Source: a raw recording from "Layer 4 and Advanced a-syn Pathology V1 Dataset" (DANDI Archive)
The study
Alpha-synuclein preformed fibrils, which seed Lewy-like aggregates, were injected into mouse primary visual cortex (V1). Neuronal calcium was then imaged in vivo to follow layer 4 activity at 3-6 months and, in other mice, activity at an advanced stage of pathology.

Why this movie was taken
It is one of many runs in the collection, not chosen for what it shows, and may be uneventful. Live Scnn1a-Cre:GCaMP8s mouse 1845, V1, 5 months after injection; the file does not say whether it received fibrils or was a control. The run is labelled DG, read as drifting gratings; stimulus times are not stored. GCaMP8s, mainly in layer 4 excitatory neurons, brightens when they fire; it does not label aggregates. Left: two-photon fluorescence, fixed contrast. Right: same field, dF/F above each pixel's 30th percentile in this clip, black 0% to white +51%; decreases are not shown, fine speckle is noise and embossed edges are motion. Raw frames 489-1088 of 1500 (10 Hz), 4 averaged per frame, so 0.4 s per frame, 0-59.6 s. Frames were resized, smoothed and rigidly aligned (shifts up to 5 px, which can affect the borders). Bleaching was not corrected. Spatial scale not recorded; view may be rotated or mirrored.

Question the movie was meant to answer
Does fluorescence in this V1 field change during the visual stimulation run, and if so where and when?

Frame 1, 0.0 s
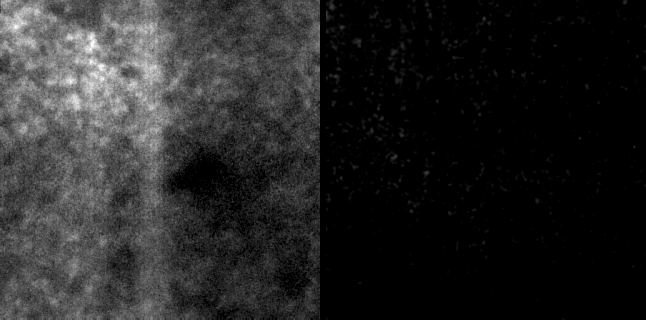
Layer 4 excitatory neurons of mouse V1 are the main cortical target of visual input from the thalamus, and they pass it on to layer 2/3. When they fire, calcium enters through voltage-gated channels and binds GCaMP8s, which brightens within tens of milliseconds and fades over a few hundred. In healthy V1, drifting gratings drive subsets of these cells according to orientation and direction, while surrounding dendrites and axons (neuropil) often brighten together. The study asks whether alpha-synuclein seeding alters this activity; because this mouse's treatment is unknown, the clip cannot answer that alone.

At this moment the network is near its resting level. The dF/F map holds only faint, scattered speckle, with no cell-sized transient and no field-wide rise, so any firing is too sparse or weak to stand out. Baseline GCaMP8s is a mottled haze, strongest in one patch, where blurred spots could be somata or clumped neurites; most of the signal is probably neuropil. The large dark area beside the bright strip is probably a vessel or its shadow, though sparse expression is possible. The strip itself is too straight to be read confidently as anatomy. Whether a grating is on screen now is unknown.

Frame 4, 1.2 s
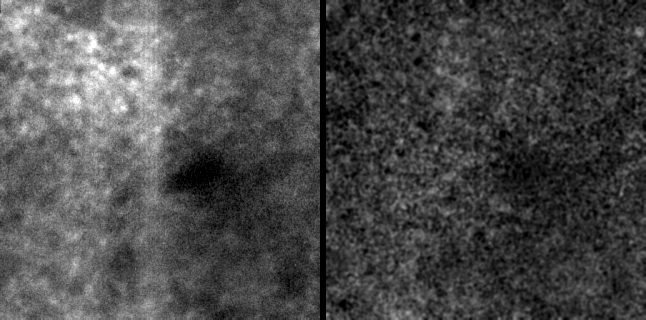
The field brightens as a whole, and layer 4 may be gaining calcium together, but this rise alone does not show that neurons are firing. GCaMP8s changes little for the first 0.4 s and rises faintly by 0.8 s, mostly away from the strongly labelled patch. By 1.2 s dF/F has climbed across nearly the whole field, about 19% on the median, with no soma standing out. If the rise is neural, many dendrites and axons must be active at once. In superficial mouse V1, such neuropil signals are coherent over at least 200 µm and follow gratings more reliably than single cells do (PMC5519560). The dark area is too dim to measure well, so its weaker rise says little about what lies there.

Thalamic drive at grating onset could recruit neuropil this quickly, and so could a change in arousal or running; without stimulus times, neither can be assigned. Excitation power or stray light from the screen could also brighten the field. The fine texture of the labelled tissue does not change, so a large shift in focal depth is unlikely.

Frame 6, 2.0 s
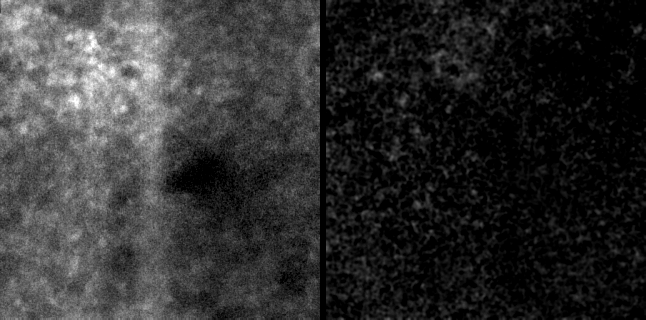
The shared rise in fluorescence is ending: dF/F falls across the field by 1.6 s and is close to its resting speckle by 2.0 s. If calcium caused it, decay within about 0.8 s fits neuropil that fired briefly and then cleared its calcium through pumps and exchangers, with GCaMP8s following quickly. A change in illumination or stray light could reverse this fast too, so the decay does not settle the cause.

The fall is uneven. Within the strongly labelled patch, a few compact spots become distinct by 1.6 s and persist at 2.0 s, at least one over a bright baseline spot, with a weak haze around a nearby dark, cell-sized gap. These are probably somata or neurite clumps holding calcium or firing a little longer, while the gap could be an unlabelled cell or a small vessel. They are faint, at about 10 to 15% above their surroundings, but the labelled tissue stays steady here, so they are not simply produced by movement.

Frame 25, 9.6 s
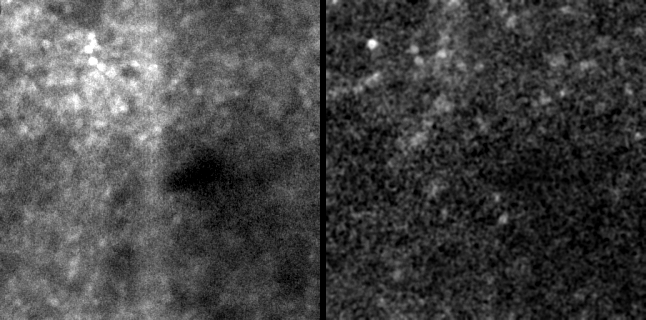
Individual neurons or neurites now become active, each on its own schedule. By 3.6 s a compact spot in the strongly labelled patch starts a large GCaMP8s rise, and it reaches about 40% by 4.0 s. It holds there to about 6.8 s, is roughly half as bright at 7.2 s and lingers to the end, far slower than one brief GCaMP8s transient, so the cell probably fired a prolonged train or repeated bursts. Fainter spots nearer the bright strip join it at 4.0 s. On the weakly labelled side, a spot beside the dark area is active from 4.0 to about 7 s, a close neighbour joins by 7.2 s, and a spot near the field edge flares at 7.6 s.

At 9.6 s activity is broader: a different spot in the patch, raised since 9.2 s, is now brightest, the first remains weakly active with a neighbour, and a thin streak nearby suggests a dendrite or axon filling with calcium. This could be selective recruitment by a grating or spontaneous firing.

The field-wide level also rises and falls between these moments without tracking the spots, so the two have at least partly separate causes. At 5.6 s the strip slides briefly against the labelled tissue, so the stripes there come from movement.

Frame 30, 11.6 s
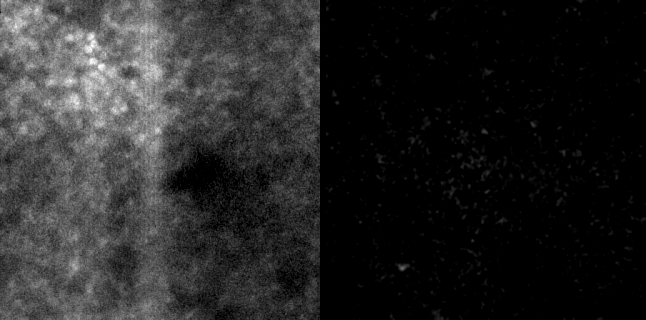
The recruited neurons or neurites fall quiet together over about a second. In the strongly labelled patch, the spot brightest at 9.6 s dims through 10.4 s, while a neighbour brightens slightly at 10.0 s, holds at 10.4 s, and is nearly gone by 10.8 s. The streak and the spot beside the dark area fade over the same period. These staggered declines fit cells stopping at slightly different moments and then clearing calcium. Loss of a shared drive, such as a grating ending, could cause this, as could the end of a spontaneous episode.

The drop at 11.6 s is different. After the spots have faded, dF/F goes nearly black across the field within 0.4 s, a fall of about 11% that leaves most pixels below their reference level. GCaMP8s could decay that fast, so a loss of shared neuropil calcium is possible, but most cells already looked quiet and a change in illumination or stray light would do the same. The labelled tissue keeps its fine texture, so a focal shift is unlikely. Weak activity could be hidden here, and one faint spot far from the patch remains visible.

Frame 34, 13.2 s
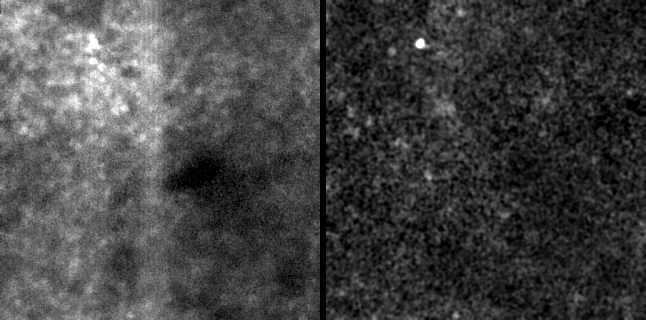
One neuron or neurite in the strongly labelled patch starts firing hard while its neighbours are recruited only weakly. The field stays nearly black at 12.0 s, then several compact spots emerge by 12.4 s, before the general background returns. One of them keeps climbing through 12.8 s and reaches the top of the dF/F scale at 13.2 s, and the matching cluster in the fluorescence image visibly brightens, while a close neighbour stays faint. GCaMP8s rises within tens of milliseconds, so a climb over about 0.8 s suggests calcium building up across many spikes rather than one brief burst. Tuned input from a grating could select this cell, but so could spontaneous bursting.

A diffuse glow near the bright strip at 13.2 s may be local neuropil. The wider rise at 12.8 to 13.2 s reverses the earlier drop and follows the spots' onset, so the two probably have at least partly separate causes. Illumination or a broad neuropil response remains possible for the background, whereas the unchanged tissue texture argues against focus.

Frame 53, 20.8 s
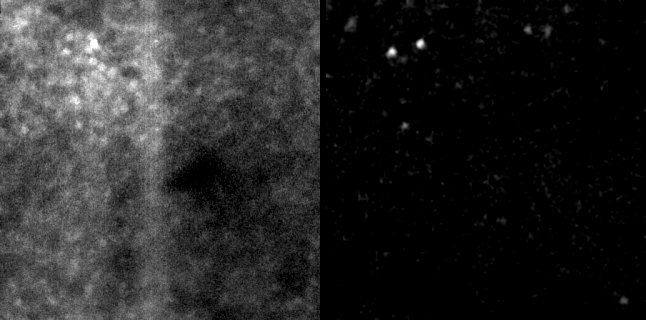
A second neuron or neurite in the strongly labelled patch joins the one that was already firing, and both are active at the end of the interval. The first stays well above its surroundings throughout, so its weak look at 15.6 s comes mostly from the darker field. Its neighbour, faint at 13.2 s and near rest by 15.2 s, climbs from 15.6 s and is strong by 16.8 s. Both dim at 19.2 to 19.6 s and recover by 20.8 s. GCaMP8s clears too fast for one burst to last this long, so repeated firing is likely. Their separate onsets argue for two cells, or independently active branches, while the later shared dip and recovery suggest common input, from a grating or from internal network activity.

Recruitment elsewhere is sparse but lasting. A distant spot near the field's edge on the weakly labelled side appears by 16.8 s with a brief local haze. The haze clears within about a second, while the spot stays active through 20.8 s. Another spot, at the lower edge of the patch, flares at 20.0 s and is already falling by 20.8 s.

At 20.8 s the pair stands out while general fluorescence drops, so its calcium signal is separate from whatever moves the background.

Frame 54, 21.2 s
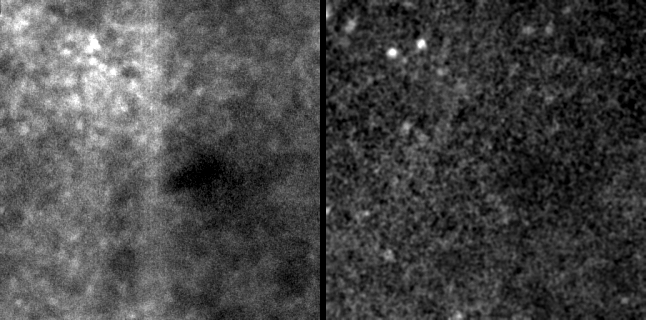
The same two neurons or neurites in the strongly labelled patch keep firing, or at least keep their calcium high, with no clear new recruitment nearby. Both stay strong in dF/F while the surrounding level jumps from nearly black to a grainy rise across almost the whole field within 0.4 s. If a large neuropil volley had reached these cells as strong shared input, a further climb might be expected, but they are already near the top of the display scale, which could hide one.

The field rises by about 18% and this undoes the preceding drop. The labelled tissue keeps its fine texture and position, so a focal shift is unlikely, but illumination, stray light and broad neuropil calcium cannot be told apart. The weaker rise over the dark area does not help, because that region is too dim to measure.

A few faint compact spots appear away from the pair. The one at the lower edge of the patch was already active at 20.0 s and is now fading. Others, on the lower part of the strongly expressing side, may be weakly active cells lifted back above the reference level, and one frame cannot separate these.

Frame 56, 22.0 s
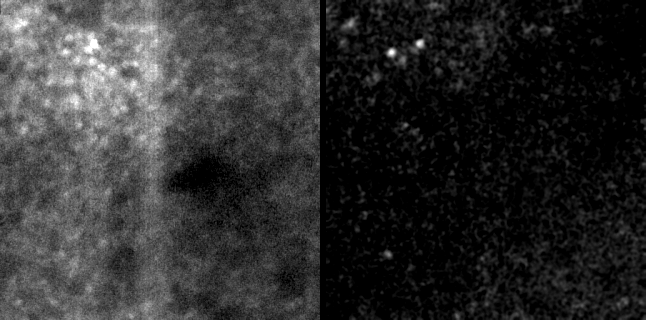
The paired neurons or neurites in the strongly labelled patch stay active while the tissue around them dims, so their calcium signal is not just part of the field-wide rise. Both remain bright at 21.6 and 22.0 s, about 40% above their reference level once the field-wide change is allowed for, which fits continued repeated firing. A faint companion beside them also remains visible at 22.0 s.

Two weaker spots are also really active. The one at the lower edge of the patch roughly doubles at 21.6 s as its surroundings darken, then falls back by 22.0 s, as a brief GCaMP8s transient could. Another, farther from the patch, persists throughout.

The background falls unevenly: it is darkest first on the weakly labelled side above the dark area, then across the middle, with faint signal left around the patch and in the far lower corner. Uniform dimming alone therefore fits poorly; uneven stray light or local neuropil decay could contribute.

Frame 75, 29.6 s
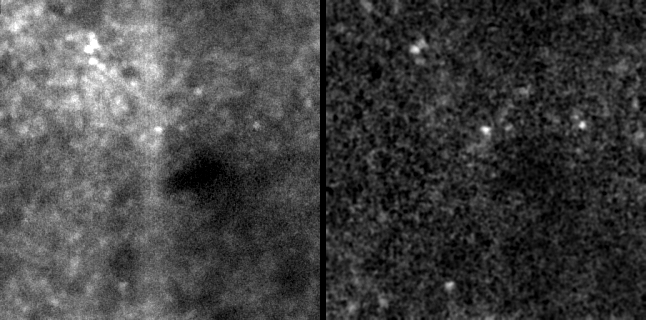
Layer 4 activity moves to different neurons or neurites, and one that fired earlier returns. The pair in the strongly labelled patch has almost stopped by 23.2 s. From 23.6 s a spot almost touching one of the pair brightens, and it is strong by 24.0 s. It lies at the place of the first neuron to fire strongly in the clip, at 3.6 to 6.8 s, so this is probably the same cell active again about 20 s later. Two faint spots nearer the strip that accompanied it then are also active again at 24.0 to 25.2 s. It stays strong at 25.6 s, weakens at 27.2 s, and returns with two faint neighbours by 28.4 s. A spot in the far corner of the strongly labelled side flares between, strongest near 25.6 s.

Recruitment then widens on the weakly labelled side. A spot there is clear by 27.2 s and still active at 29.6 s, and others flank it toward the field edge at 28.4 s, when the background is nearly black, so a general brightening cannot explain them. At 29.6 s a spot by the bright strip is strong, with a hazy streak that may be a neurite. Repetition of a grating could bring the same cells back, but without stimulus times chance or spontaneous recurrence remains possible.

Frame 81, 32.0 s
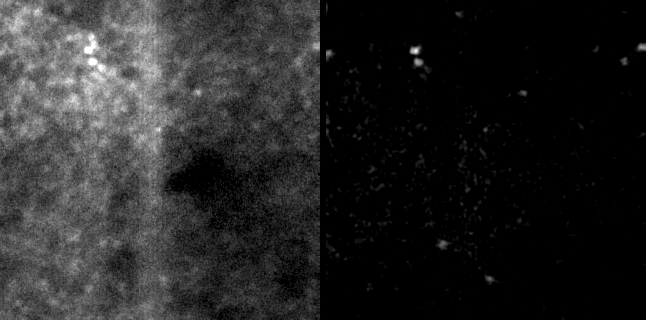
Layer 4 shows its most coordinated recruitment so far, then activity hands over to another subset. At 30.0 s several neurons or neurites on the weakly labelled side switch on almost together: one above the dark area and two near the field edge, all strong by 30.4 s, while a second spot joins the one by the bright strip. The cell already active on that side at 29.6 s is fading by 30.4 s, so the group is not simply one synchronous burst. Shared input, perhaps a grating or a spontaneous population event, could recruit them this way.

They decline at different rates: the strip spots are nearly gone by 31.6 s, but the one above the dark area is still faint at 32.0 s. The background drop at 30.8 s exaggerates the fall, yet they stay weak when it partly recovers.

At 31.6 s a spot in the strongly labelled patch becomes active just below the neuron that has been firing there since 23.6 s, and that neuron strengthens again, so the two now form a bright pair. A new spot also appears far below them. The pair stays bright at 32.0 s while the field goes nearly black, again separating cell activity from the background swing.

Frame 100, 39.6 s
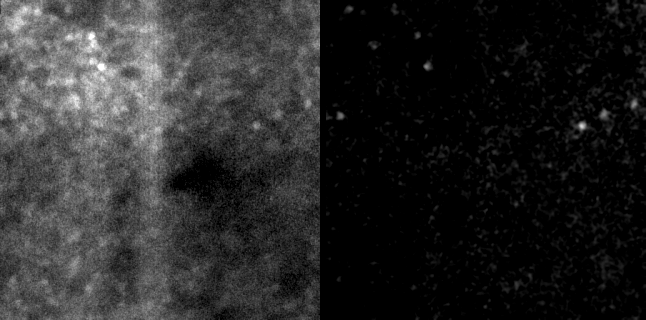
Layer 4 activity again passes between neighbouring neurons or neurites. In the strongly labelled patch, the pair active at 32.0 s fades by 33.2 s as a spot just above it reaches high dF/F. That spot stays strong at 34.4, 36.0 and 37.2 s, then falls to about a third of its peak by 39.6 s, which suggests several seconds of repeated firing. A cell or branch at the field edge on the same side switches on at 34.0 to 34.4 s, is strongest from about 35 to 37.6 s, and is still clearly raised at 39.6 s. Another, below the original pair, emerges clearly at 37.2 s and outlasts its upper neighbour. Such staggering fits separate inputs or tuning better than one shared burst.

On the weakly labelled side, two spots bright at 33.2 s return weakly at 39.6 s beside a stronger one, which is the same site that led recruitment there at 27.2 s. Another is active at 34.4 s and again at 38.4 s. This recurrence could reflect repeated grating drive or spontaneous bursting.

At 34.4 s the patch also shows hazy local rises, possibly neuropil. The background drop at 39.6 s hides part of what is still active.

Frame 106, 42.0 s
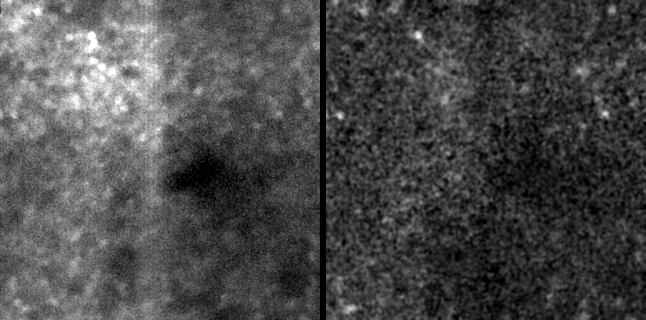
Layer 4 activity moves from the weakly labelled side to scattered neurons or neurites on the strongly labelled side. Three spots near the weak-side edge lead at first: the one brightest at 39.6 s dips as its neighbours rise at 40.0 s, two are prominent at 40.4 s, and all weaken by 40.8 s. A strong-side edge spot and one in the far corner peak around then. The upper spot in the patch recovers to about 30% by 40.8 to 41.2 s, while its lower neighbour flares only briefly at 40.8 s. Most fade by 41.6 s. Such offsets fit several seconds of separately timed bursts, grating-driven or spontaneous, better than one volley.

At 42.0 s the whole field jumps by about 12%, while few spots rise with it. The labelled tissue keeps its fine texture and position through the jump, so a shift in focal depth is unlikely. A change in illumination or stray light is one explanation. Broad neuropil activity is another, and the haze in the patch could be its local part, but nothing here separates them. Several spots that reappear in this frame were already active and are probably only lifted by the brighter field.

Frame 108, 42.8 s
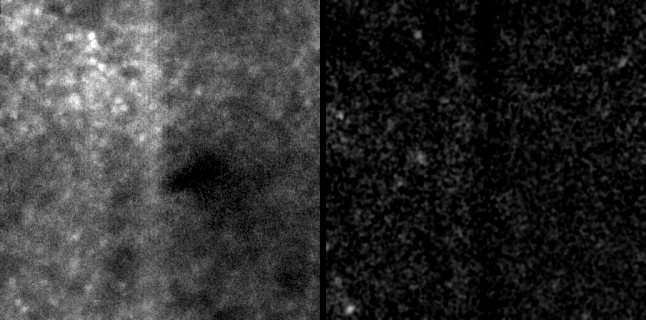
Layer 4 activity thins out, but a few neurons or neurites keep or gain calcium as the field dims. The far-corner spot on the strongly labelled side strengthens by 42.4 s and remains the clearest at 42.8 s, so continued firing is likely. The edge spot on that side holds at about 20% throughout, once the darker field is allowed for, while the spot at the top of the patch fades steadily. The weak-side spots seen at 42.0 s are nearly gone by 42.8 s.

Below the patch, a faint haze at 42.4 s condenses into a modest spot at 42.8 s against the falling background, probably a cell or branch starting to fire. A short streak near the weak-side edge could be a neurite, though both rest on little evidence.

The patch haze clears within 0.8 s, as brief neuropil activity could. The strip slides slightly sideways against the labelled tissue, which explains the dark band along its edge. The tissue's texture stays the same, so this movement does not explain the wider fall, which illumination or fading neuropil calcium could produce.

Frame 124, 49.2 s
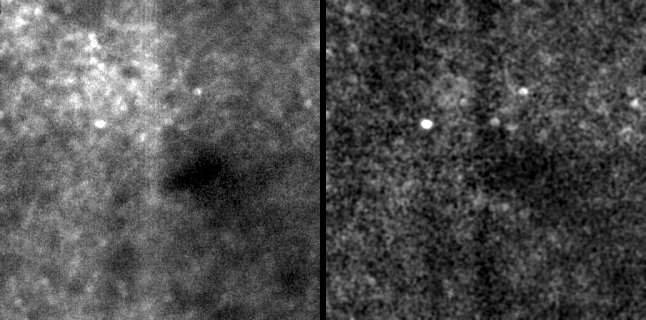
One neuron or neurite at the lower border of the strongly labelled patch produces among the strongest, best isolated calcium rises so far. It is only modestly bright at 46.0 s, reaches the top of the dF/F scale by 47.2 s and stays there through 49.2 s. It is also obvious in GCaMP8s fluorescence and survives the near-black field at 48.0 s. Holding calcium this high for at least 2 s implies sustained or repeated firing, driven by a grating or intrinsic bursting.

Before this, weak spots gather on the lower strongly labelled side from 44.0 to 46.0 s, then fade by 47.2 s. On the weak side, an edge spot is active from 47.2 s, and by 49.2 s another near the strip is bright in both views, with a faint streak that may be its neurite. Two spots beside the strip, seen at 46.0 s, return then too.

A hazy, roughly round area in the patch at 49.2 s could be local neuropil or a larger soma, in which case the compact spots might be neurites. The wider rise again reverses a field-wide drop, so it is weak evidence of firing.

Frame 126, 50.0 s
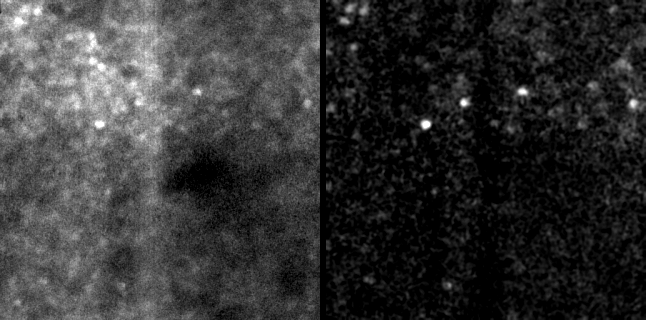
Layer 4 recruits another neuron or neurite while the cell at the lower border of the strongly labelled patch keeps firing. The newcomer, beside the strip, is barely raised at 49.2 s, modest at 49.6 s and strong at 50.0 s, when it also stands out in GCaMP8s fluorescence. Its climb over about 0.8 s as the field turns nearly black suggests calcium building over several spikes. The border cell and the two on the weakly labelled side stay bright, so these four overlap despite different onsets; shared grating drive or spontaneous activity could sustain them. One of the weak-side cells, above the dark area, was also part of the group that switched on at 30.0 s.

A small cluster in the far corner of the strongly labelled side also emerges, with a weaker spot far below the patch. Two faint spots near the dark area's lower edge peak at 49.6 s and vanish, perhaps a brief burst.

The patch haze looks weaker mainly because the field has darkened. Relative to its surroundings it stays slightly raised, so it could be local neuropil or out-of-focus structure, and its link to the spot at its rim remains unclear.

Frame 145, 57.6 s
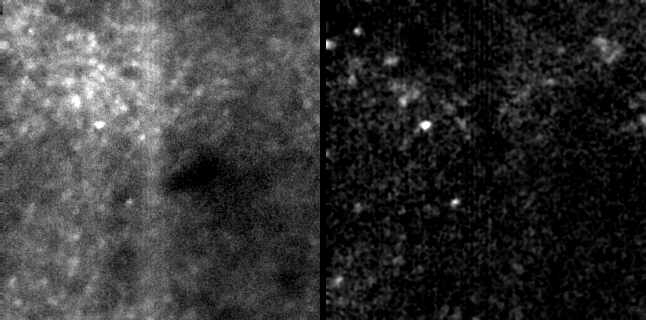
One neuron or neurite at the lower border of the strongly labelled patch stays active while its earlier partners drop out. It has been strong since 46.4 s, weakest at 52.4 s when the whole field falls nearly black, and back at the top of the scale by 55.2 to 57.6 s. About 11 s of high calcium implies repeated firing. That is hard to attribute to one short burst, although repeated or long gratings, intrinsic bursting or poor calcium clearance remain possible. Without the treatment, it cannot be linked to alpha-synuclein.

The cell beside the strip and the one above the dark area fade gradually. Both are well below their 50.0 s peaks by 53.6 s and nearly at rest soon after 55 s, so they probably lost their drive.

New recruitment is sparse: a spot below the dark area builds from about 53 s, is clearest at 55.2 s and weakens by 56.4 s, when another below the patch is strong and persists. At 57.6 s hazy clusters rise in the patch and on the weak side by about 10%, perhaps local neuropil, but the patch's baseline texture also shifts, so focus may contribute.

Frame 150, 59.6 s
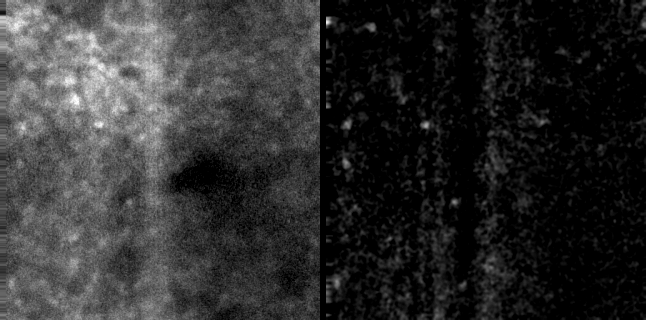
The neuron or neurite at the lower border of the strongly labelled patch begins to wind down after more than 11 s of high calcium, but it is still active when the clip ends. It is at the top of the dF/F scale at 58.0 s, then falls stepwise to about half that by 59.6 s, slower than GCaMP8s clears one burst, so firing probably tapered without stopping. The spot below the patch weakens mostly between 58.0 and 58.4 s, and the patch haze thins. A spot near the strip flares only at 58.0 to 58.4 s, while two toward the strong-side edge emerge by 59.2 to 59.6 s.

The tissue probably moved sideways: from 58.8 s the strip shifts against the aligned cells, leaving paired dark and bright bands. The strip is therefore probably optical rather than anatomical. The labelled texture also matches the rest of the clip least well here, so accompanying depth movement could exaggerate the decline and blur the edge spots.

Across the clip, V1 shows sparse, shifting activity, but without stimulus times it cannot be assigned to gratings, nor, without treatment, to alpha-synuclein.

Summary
In V1, layer 4 excitatory neurons receive thalamic visual input and relay it to layer 2/3. Firing admits calcium, which GCaMP8s reports. Here compact neurons or neurites, which cannot be told apart, were sparsely and unevenly active against a haze that is probably mostly neuropil. The clip opens near rest. From 3.6 s single spots fired in the strongly labelled patch, and from 4.0 s on the weakly labelled side beside the dark area; by 11.6 s most were quiet. In the patch, one neuron fired from 12.4 s with a neighbour from about 16 s, then the first neuron of the clip returned from 23.6 s, and others followed from 31.6 and 32.4 s. On the weak side, an edge spot fired from 16.8 s, and several spots switched on together near 30.0 s. Staggered activity continued to 42 s, then thinned. One neuron or neurite at the patch's lower border held high calcium from 46.4 s and was at about half its level at 59.6 s. The field also swung by about 10% either way without tracking these spots. Tissue texture did not follow the swings, so focus and movement explain few of them; illumination and shared neuropil remain open.

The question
The movie answers partly. Fluorescence changes locally and repeatedly: in the strongly labelled patch (3.6-10.4, 12.4-33.2 and 32.4-42.4 s), on the weakly labelled side (4.0-11, 16.8-20.8, 25.6-41 and 47.2-55 s), near the strip (28.8-30.8 and 49.6-55 s) and at the patch's lower border (46.4-59.6 s). The 29.6 s frame shows several active spots that are absent at 0.0 and 11.6 s. Spots that persist while the field darkens, as at 20.8, 32.0 and 48.0 s, are the best evidence for firing. Single field-wide jumps (1.2, 21.2, 42.0 s) and the banding at 59.6 s are not reliable activity. However, about 17% of the field-wide variance follows a regular 4 s rhythm. The same rhythm leads in four of five grating-labelled runs compared, but not in one spontaneous run from another mouse. A stimulus cycle could produce it through neuropil, which follows gratings reliably in superficial V1 (PMC5519560), or through screen light. Without stimulus times, none of this can be called a grating response, nor, without treatment, an effect of fibrils.

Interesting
1. Some neurons or neurites kept calcium high for about 10 s: one in the patch (12.4-22.4 s), one at the field edge (34.4-42.8 s) and the border cell (46.4-58 s and still raised at the end). This could mean sustained or repeated input, intrinsic bursting or slow calcium clearance. I am fairly sure the rises are real, but unsure of their cause. Faster frames with spike inference, aligned to stimulus times, or targeted electrical recording would help.

2. The neuron that fired first (3.6-6.8 s) fired again from 23.6 s with two of the same companions, and 4.0 and 24.0 s are the most alike of any moments more than 10 s apart. A repeated grating could recall the same tuned cells, but so could a spontaneous ensemble. Confidence is high that the site is the same and low about why. Stimulus times and the full run would show whether the 20 s interval repeats.

3. Several weak-side spots switched on together near 30.0-30.4 s, and about half of the 12 sites active then, some elsewhere in the field, were raised again at 49.6-50.8 s. They could be a small ensemble with shared input, or branches of one cell. Confidence is low to moderate, since half is only slightly more than chance gave at other times. Correlations across the full run and other runs, compared with shuffled data, plus structural tracing, would distinguish these.

